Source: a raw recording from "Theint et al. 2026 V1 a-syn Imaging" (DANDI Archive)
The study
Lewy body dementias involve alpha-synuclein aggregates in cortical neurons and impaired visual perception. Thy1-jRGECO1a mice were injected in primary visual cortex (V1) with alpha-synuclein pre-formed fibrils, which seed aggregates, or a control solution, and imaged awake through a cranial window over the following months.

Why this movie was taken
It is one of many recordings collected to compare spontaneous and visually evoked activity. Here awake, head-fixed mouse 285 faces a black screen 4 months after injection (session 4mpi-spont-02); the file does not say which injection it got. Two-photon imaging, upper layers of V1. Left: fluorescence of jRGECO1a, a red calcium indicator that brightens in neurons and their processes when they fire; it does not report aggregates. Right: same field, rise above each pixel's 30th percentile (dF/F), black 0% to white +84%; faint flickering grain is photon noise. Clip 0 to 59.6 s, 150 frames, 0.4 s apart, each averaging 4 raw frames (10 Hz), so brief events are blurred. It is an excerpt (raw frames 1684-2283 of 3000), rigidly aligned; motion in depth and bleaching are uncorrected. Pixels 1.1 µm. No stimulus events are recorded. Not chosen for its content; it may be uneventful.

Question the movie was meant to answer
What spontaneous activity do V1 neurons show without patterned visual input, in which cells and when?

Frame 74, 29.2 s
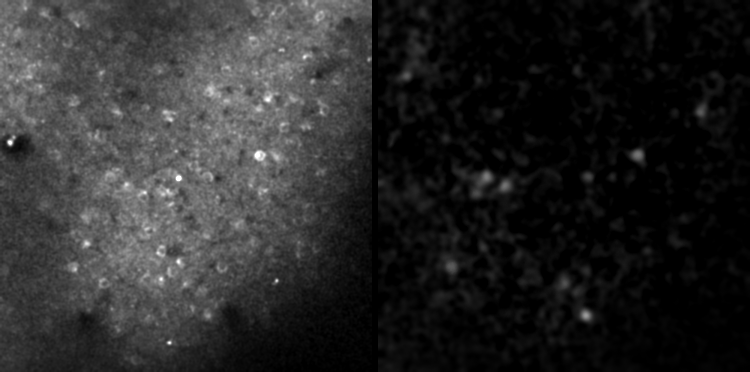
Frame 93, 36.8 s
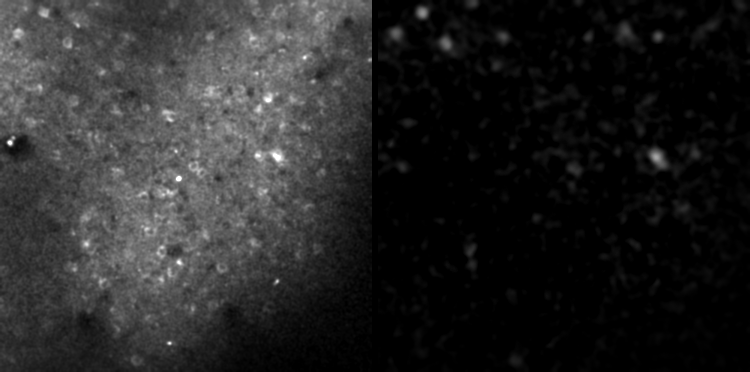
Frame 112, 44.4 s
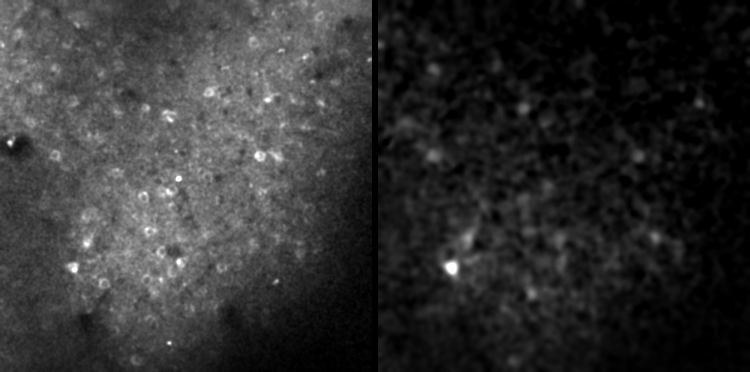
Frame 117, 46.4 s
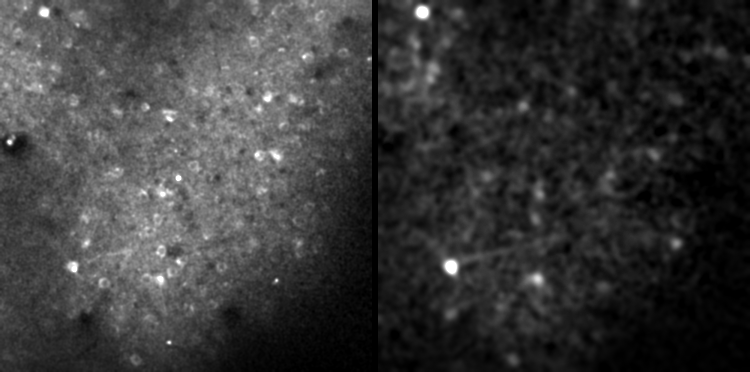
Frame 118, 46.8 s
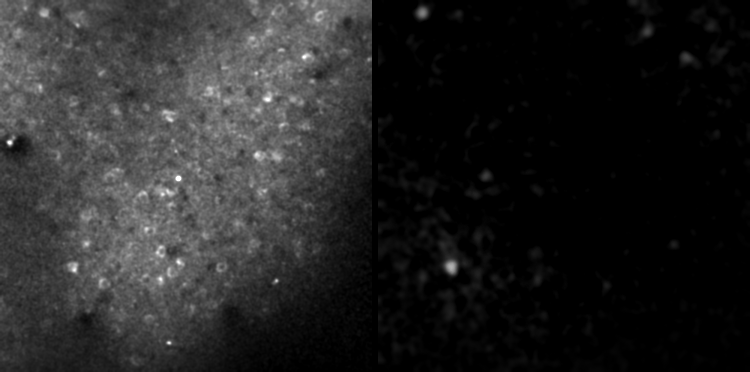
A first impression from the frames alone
A three-cell micro-cluster returns in different combinations during the second half. Seen: the same three positions appear together at 29.2 s. Two or more return at 47.6, 48.4, 52.4, 56.8-57.2 and 57.6 s, with single members at 46.8, 50.8 and 51.2 s. They appear both in broad episodes and in quiet frames such as 47.6 and 52.4 s. The notes report them as separate local events. Inference: this may be a small local assembly with incomplete recruitment on each occasion. Shared dendritic or neuropil contamination, or clonal or common afferent input, could also link such near neighbours.

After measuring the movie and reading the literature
Three close cells fire in shared bouts
Three neighbouring spots in one mouse's visual cortex switched on together in three bouts within a minute, but six distant cells joined all three bouts too, so the trio may simply be the close-lying part of a scattered co-active group.

First, what did not support the stronger claim. Whether closeness matters needs a test that keeps each cell's activity and shuffles positions. Across nine ways of extracting the signal, one gave p below 0.05 (range 0.027-0.30). Dropping any one bout gives p 0.31-0.37. The full recording, and the same cells on another day, could not be examined.

What is seen. In one movie, three spots 22-34 µm apart brighten in three bouts, with all three above threshold in 5 of 150 frames and pairs or single members in others. At 29.2 s the rises are 20-35%. One spot is a ring-shaped cell body, one a cap with side processes, one a compact spot that could be a dendrite. They are the best-correlated compact triplet of 247 (mean r 0.43). Outside the bouts the trio vanishes (rank 55), although A and B still correlate at 0.41.

Could processing have made it? Averaging four raw frames cannot create the bouts, but it blurs timing below 0.4 s, so near-coincidences merge and order cannot be resolved. The excerpt holds 600 of 3000 raw frames, so three bouts may not be typical. One optical plane mixes some out-of-focus light. The black-clipped right panel was used only for viewing; the left was measured. Lateral shifts are at most 0.4 px and track the signals weakly; axial motion was not measured directly.

What it probably is. Six of 124 ROIs more than 60 px away are active in all three bouts, and two at 128-149 px correlate 0.65-0.71 with the trio mean. Removing one component estimated only from far cells cuts the trio's mean r from 0.43 to 0.25. This points to a scattered co-active group with three close members. Against that, a residue of 0.20-0.25 persists, ranked 1st to 7th of 247, and no far cell fits A+C as well as B does. A modest local bias remains possible. Cause (arousal, movement, wiring, lineage) is untested.

Repeats. Three of five other movies have a compact triplet above the time-shift null, two of them by small margins; none of five passes the position test.

Literature. Compact correlation modules tested by permuting positions are reported in auditory cortex (PMC6968873), and variable-membership spontaneous ensembles in V1 (PMC8376248). What is left as new is a single example. The source paper was unreadable, and the injection is unknown, so nothing links the trio to alpha-synuclein.

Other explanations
1. True local micro-assembly, about 25%. For: rank 1 of 247; residue after far-cell removal (ranks 1-7); AB in the top 0.6% of near pairs. Against: 8 of 9 position-permutation variants are not below 0.05; the weakest-pair version gives p 0.23-0.51; familywise p for triple frames 0.14; trio absent outside three bouts. Lineage, wiring and common afferents are untestable here.

2. One neuron sampled repeatedly, or optical/neuropil crosstalk, about 10%. For: B is a spot and could be a process; demixed AB is 0.69, higher than before demixing. Against: separate peaks 22-34 µm apart, demixed r 0.36-0.69 rather than 1, each active alone, A a ring soma.

3. Motion in depth, about 5%. For: all three dim in the mean; neighbour (117,171) anticorrelates with A and B (-0.32, -0.37); texture similarity dips at 48-50 s. Against: lateral shifts at most 0.4 px, correlations with traces at most 0.21; similarity vs traces -0.18 to 0.13; the largest dip, near 11 s, does not recruit the trio together. Axial position was not measured directly.

4. Fixed order A-B-C: not supported. Asymmetry at least as large in 16%, 27% and 87% of 777 correlated pairs; centres of mass do not keep one order.

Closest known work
Nearest: PMC6968873 (opened), two-photon spontaneous activity in mouse auditory cortex. Same: correlated groups tested by permuting cell positions, and found more compact than chance in all four mice, ranging from distributed clusters to compact, highly correlated ensembles. Differs: auditory cortex, whole modules, weeks of sessions. Left as new: only one V1 trio in one minute, which does not clearly pass the equivalent test.

PMC8376248 (opened): L2/3 V1 ensembles in spontaneous activity, coactivity against circular shifts, transient and stable membership. Same area and phenomenon; no claim about close trios in the passages read.

PMC10774145 (opened): optogenetic ensembles in V1 amplify cells closer than 30 µm. A possible mechanism; evoked, not spontaneous.

PMC8643497 (opened): fibril-seeded mice, S1; pairwise correlations raised during whisking, unchanged when stationary. Related disease model; no micro-clusters in passages read.

PMC5519560 (abstract only): long-range coherent V1 neuropil; relevant to contamination.

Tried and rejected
- Lateral motion as the cause.
- Collapse to one source: unseeded NMF failed, giving empty components and putting the trio's spots in one component; seeded demixing kept them separate but imposes separate supports.
- Fixed order.
- General near-neighbour correlation: none.
- Finding the trio in later sessions: fields do not match.
- Looser segmentation: its top triplet (r 0.62, position p 0.013) is not ABC; two of its points flank the bright soma near (74,267), probably one split cell (inference). ABC ranks 12 of 417 there with B misplaced.
- Runs that errored: motion code (rerun in 14) and a check after three movies (rest in 18).
- Not runnable: full recording, behaviour, injection type, 10 Hz frames.

